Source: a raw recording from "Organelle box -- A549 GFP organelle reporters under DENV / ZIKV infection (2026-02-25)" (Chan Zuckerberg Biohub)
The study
Live A549 human lung adenocarcinoma cells, each well carrying one GFP-tagged organelle marker, were imaged in 3D every 6 h on a spinning-disk confocal in two uninfected wells, a dengue-infected well and a Zika-infected well, to collect organelle reporter and label-free images under each condition.

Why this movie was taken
It is one of 9 fields from the dengue well (C4) for ATP1B3, a plasma membrane marker; Zika (D4) and uninfected (A4, B4) fields are the comparison. Fields of one well may overlap and are not independent replicates. Left: GFP-ATP1B3, maximum projection that may not span the whole cell depth, gamma 0.7, fixed contrast; the brightest parts can saturate. Right: label-free phase of the same field, one plane. 0.352 µm per pixel. Four frames, at 0, 6, 12 and 18 h after the first; filming began a few hours after virus was added (exact delay and dose not given). No channel shows which cells are infected. Cells can move, divide or detach unseen between frames. No bleaching, drift or focus correction.

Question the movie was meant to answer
In a dengue-exposed well, do the distribution and brightness of GFP-ATP1B3, and the shape, number and arrangement of the cells, change over 18 h, and if so how?

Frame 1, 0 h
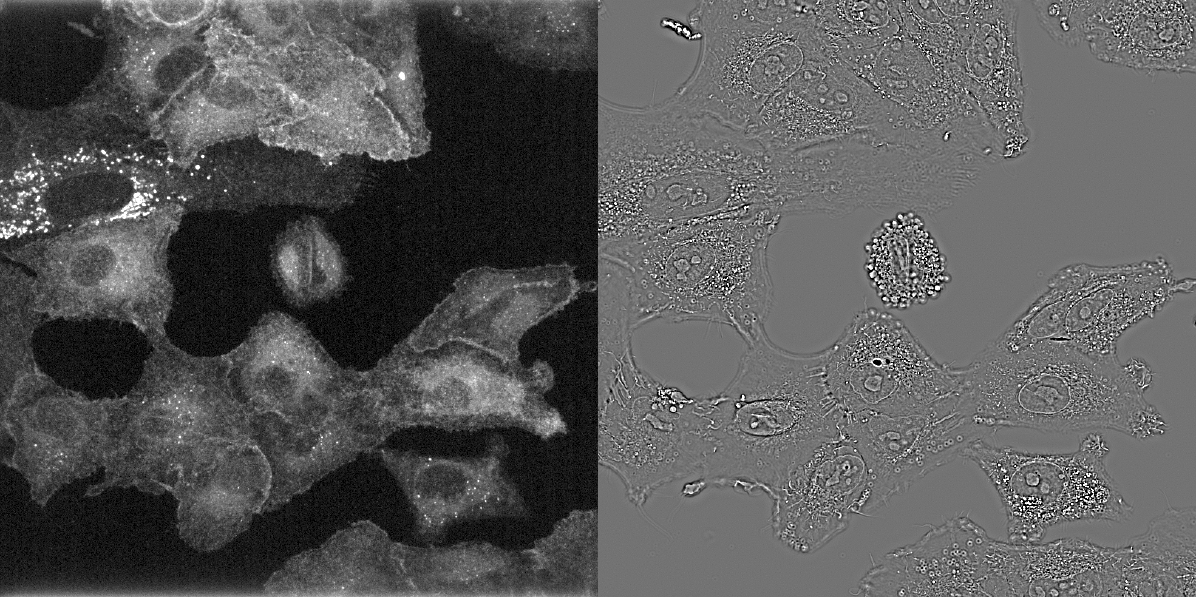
These A549 lung epithelial cells carry GFP on ATP1B3, a β subunit of the Na,K-ATPase. β subunits are known to be glycosylated in the ER, to pair with a catalytic α subunit and to escort it to the plasma membrane (PMC8192048), where the pump maintains the sodium and potassium gradients. Dengue enters by endocytosis and replicates on ER membranes, so infection could disturb the marker's synthesis, delivery or turnover; the later frames test for this.

For now the cells look healthy: spread, adherent and joined in loose islands, with intact nuclei and nucleoli in phase. ATP1B3 covers their surfaces and is strongest at free ruffled edges and where neighbours meet or overlap, as expected when membranes stack or stand upright. Haze around dark nuclei probably combines upper and lower membrane with some ER-Golgi pool, and scattered puncta are probably endosomes.

An isolated, blebbed body about 30 µm across is probably two sister cells that have just finished dividing. A thin, straight ATP1B3 line, likely their paired plasma membranes, separates two halves, each with a dark, nucleus-like zone near the line and a bright pool on the outer side. A single folded cell is possible, but phase shows no clear chromosome plates. One large cell has a dim surface but dense, bright perinuclear puncta, perhaps lysosomal GFP or autofluorescent granules. Neither this cell nor the modest cell-to-cell variation in brightness identifies infection, and this frame, already hours after virus addition, is not an uninfected baseline.

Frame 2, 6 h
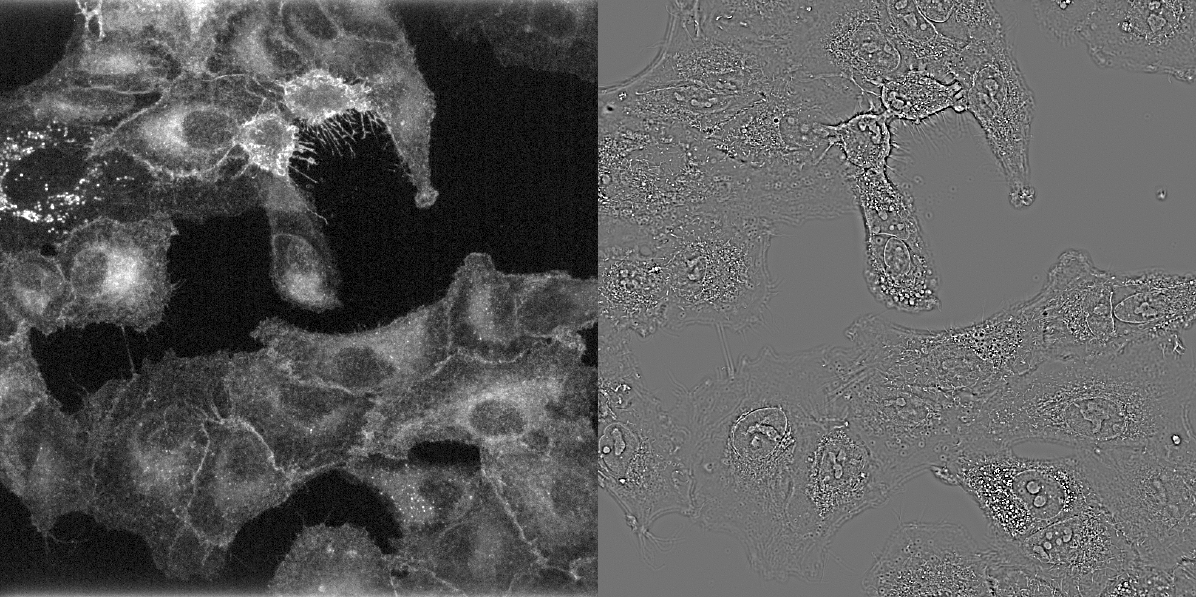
The cells are still moving, spreading and remaking contacts, with no uniform loss or internalisation of ATP1B3. The lower island has spread and packed closer: ATP1B3 now outlines more cell borders, and the once-separate cell with scattered puncta has joined its neighbours. Contacts also break: the broad arm that tied the left-hand cells to the middle of the lower island has parted, leaving only thin strands there, although the two groups still touch at the far left.

The isolated blebbed doublet has flattened and stretched into an elongated, attached pair. A nucleus with a clear envelope lies below a curved ATP1B3 border, and a second group of nucleoli above it, which fits two sister cells respreading after division.

Next to it the upper island has pulled back. Two compact cells with very bright ATP1B3 stand at its new edge, and their fringe of fibres lies on substrate that the island covered at 0 h. The fibres are therefore probably retraction fibres, left attached as cells withdrew. Whether these cells simply contracted or also divided cannot be told, but either would concentrate folded membrane in a small area without extra ATP1B3 synthesis.

A few cells have a brighter perinuclear zone, most clearly one left-hand cell; this could be ER-Golgi pool or just thickness. The granule-filled cell keeps its puncta, so they are long-lived or replenished. Nothing here is specific to dengue: cells with similar fibres appear in uninfected fields.

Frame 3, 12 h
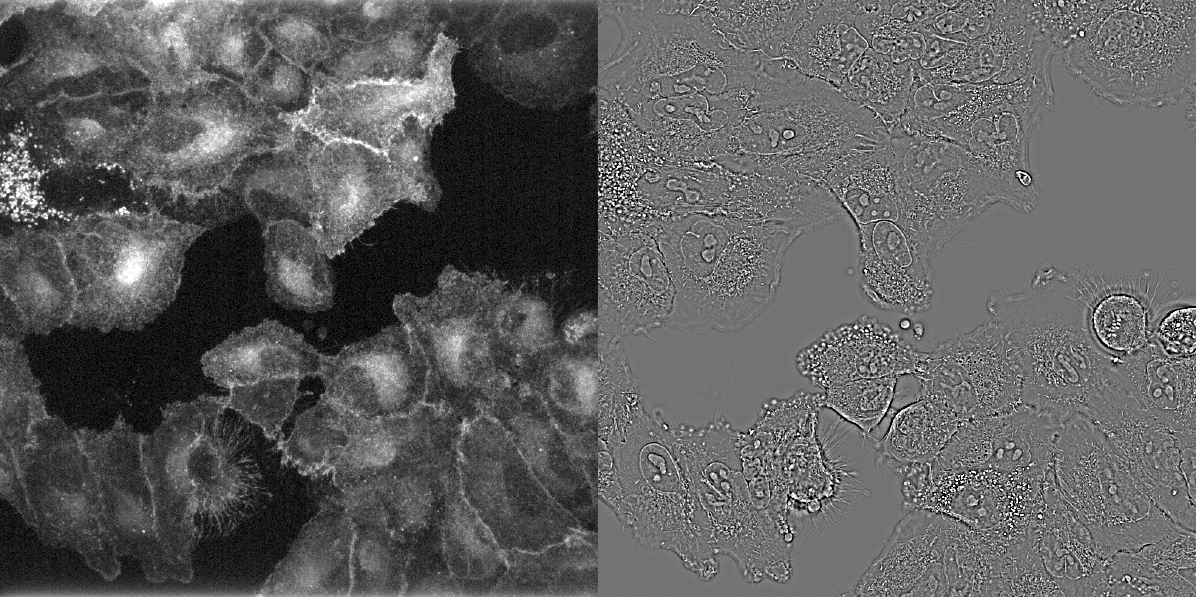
The two compact cells have probably respread: flatter cells now occupy their place, the fringe of fibres is almost gone, and ATP1B3 has thinned over the surfaces but stays strong along borders and one free edge. This supports temporary membrane folding as the cause of their earlier brightness, although identity is uncertain across 6 h.

Meanwhile the lower island has opened, leaving a gap between its left part and the rest. A cell at that gap has contracted, leaving radial ATP1B3-coated retraction fibres on ground that cells covered 6 h earlier. Two round, refractile cells appear at the right in phase. One, fringed with fibres, has lost any visible nuclear outline and carries a central band of dense bars where ATP1B3 is excluded, probably condensed chromosomes, so mitotic rounding is likely. The other is lumpier, with bright clumped ATP1B3, and is cut by the field edge; it could be dividing or detaching.

Juxtanuclear ATP1B3 is now prominent in more cells, perhaps a Golgi or recycling pool, or simply greater thickness; in one left-hand cell it has brightened at each time point so far. Surface and border signal persists, so wholesale internalisation is not evident. The granule-filled cell's puncta have gathered to one side. Dengue could contribute to the juxtanuclear build-up, but retraction fibres, cell rounding and some juxtanuclear glow also occur in uninfected fields.

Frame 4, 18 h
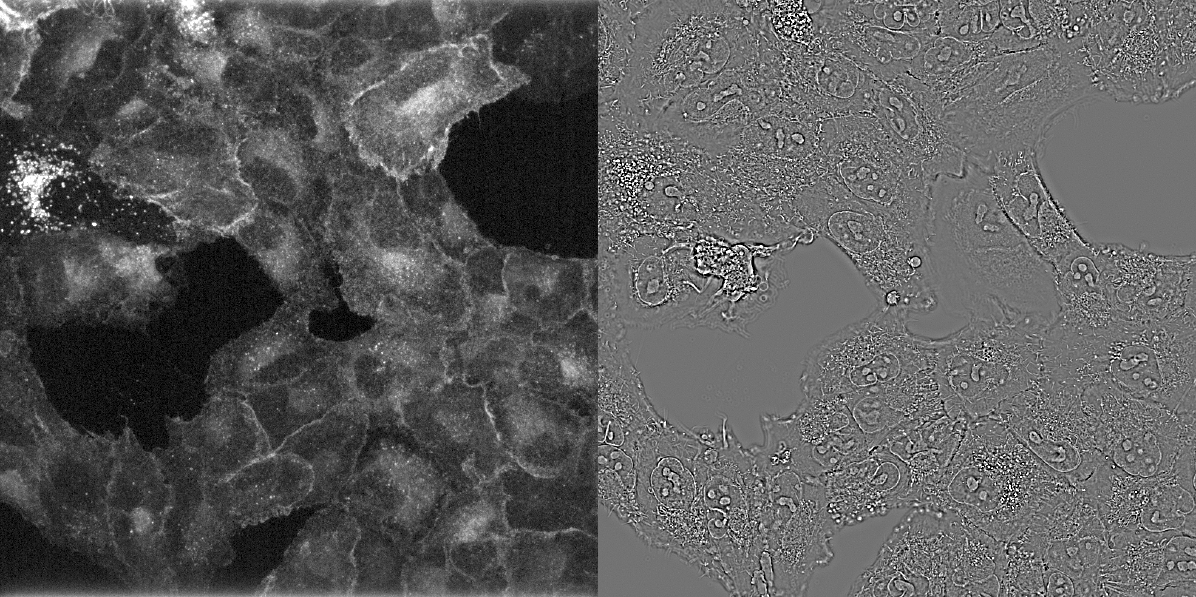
The two islands have migrated and spread into one another, closing most of the channel between them. Cells from both sides now meet across it, leaving a small enclosed hole and wider gaps elsewhere. ATP1B3 remains on surfaces and borders, and one upper cell keeps a bright, ruffled edge where it probably overlaps its neighbours.

ATP1B3 has dimmed across the sheet. Typical brightness over the cells is about 20% lower than at 12 h, and the juxtanuclear glow has softened in many cells, which argues against progressive intracellular build-up. Three uninfected fields dim by only 3-7% over the same interval as they too fill in, while another dengue field and a Zika field each lose about a third. Bleaching or crowding alone is therefore a poor explanation. Infection may lower ATP1B3 synthesis or delivery, or raise its turnover, though differences between wells and cell thickness are not excluded. Small puncta stand out in some lower cells, probably endosomes.

Both round cells are gone and flat cells fill their region, fitting completed division, though detachment remains possible. The fibre-fringed contracted cell is no longer evident, and spread cells border the nearby gap.

Two dense, granular bodies have appeared in phase: a clumped one with a ragged margin at the left island's edge, and a compact one in the upper island, packed with bright ATP1B3 clumps. They are perhaps dying or retracting cells. Blebbed clusters also appear late in another dengue field, so dengue injury is possible, but no marker here shows infection or death.

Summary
ATP1B3 is a β subunit of the Na,K-ATPase, known to carry the α subunit from the ER to the plasma membrane (PMC8192048). GFP-ATP1B3 therefore reports mainly the cell surface, plus pools being delivered or recycled. At 0 h, A549 cells formed loose islands with signal on surfaces, borders and ruffles, and one blebbed doublet was probably two newly divided sisters. By 6 h these had respread and the lower cells had packed closer, while the upper island pulled back, leaving two compact cells with bright, probably folded membrane and fibres on ground it had covered. By 12 h flatter, dimmer cells filled their place. The lower island had opened, one cell had contracted, two others were round, one probably in mitosis, and many cells had a juxtanuclear glow. By 18 h the islands had partly merged, the round cells were gone, and ATP1B3 had dimmed across the sheet. Two dense granular bodies, perhaps dying cells, had appeared. Adhesion, migration and probable division account for most of the shape changes; the late dimming is the change that sets this field apart from uninfected ones.

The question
The movie answers this partly. Surface and border ATP1B3 persists in every frame. Brightness rises locally in compact or ruffled cells (6 and 12 h) and near many nuclei (12 h), then falls by about 20% between 12 and 18 h. Three uninfected fields from two wells fall 3-7% in that interval, another dengue field and a Zika field by about a third. At 18 h bright areas cover about 5% of the cell layer here and 15-20% in the uninfected fields. At 0 h the groups overlap. Cells go from loose islands to a more continuous sheet with gaps, covering about 68% of the field at 0 h and 86% at 18 h, and visible nuclei rise from roughly 25 to more than 40, though division cannot be separated from migration into view. Uninfected fields fill in likewise, and also show retraction fibres. Widespread rounding or loss is not seen. Late dimming is thus consistent with an infection effect but does not prove one: infected cells are unmarked, the 0 h frame follows virus addition, and there is one dengue well, so well differences, thickness or focus could contribute.

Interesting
1. A left-island cell's juxtanuclear ATP1B3 peak rises from 2.4 times the local median at 0 h to 3.8 at 6 h and 4.3 at 12 h, and the clumped body occupies about the same place at 18 h. Stalled ER-Golgi traffic may precede injury, or thickening may precede collapse. Confidence is low, because identity is uncertain. Frequent imaging with Golgi, dengue NS3 and death markers would test it.

2. The granule-filled cell keeps a dim surface and bright puncta for 18 h, while the puncta change from perinuclear to clustered. It may send ATP1B3 to lysosomes, or hold autofluorescent lipofuscin. Persistence is clear; the cause is uncertain. LysoTracker, an untagged control and surface ATP1B3 staining would separate these.

3. ATP1B3-coated fibres beside contracted cells at 6 and 12 h lie on ground that cells covered 6 h earlier, and spread cells occupy or border those places 6 h later. In dividing cells, retraction fibres are known to keep a memory of the earlier shape (PMC7614879). These may likewise guide respreading, though neighbours could have moved in. Confidence is good for retraction fibres, low for guidance. Minute-scale imaging with an integrin marker and laser cutting of fibres would test it.

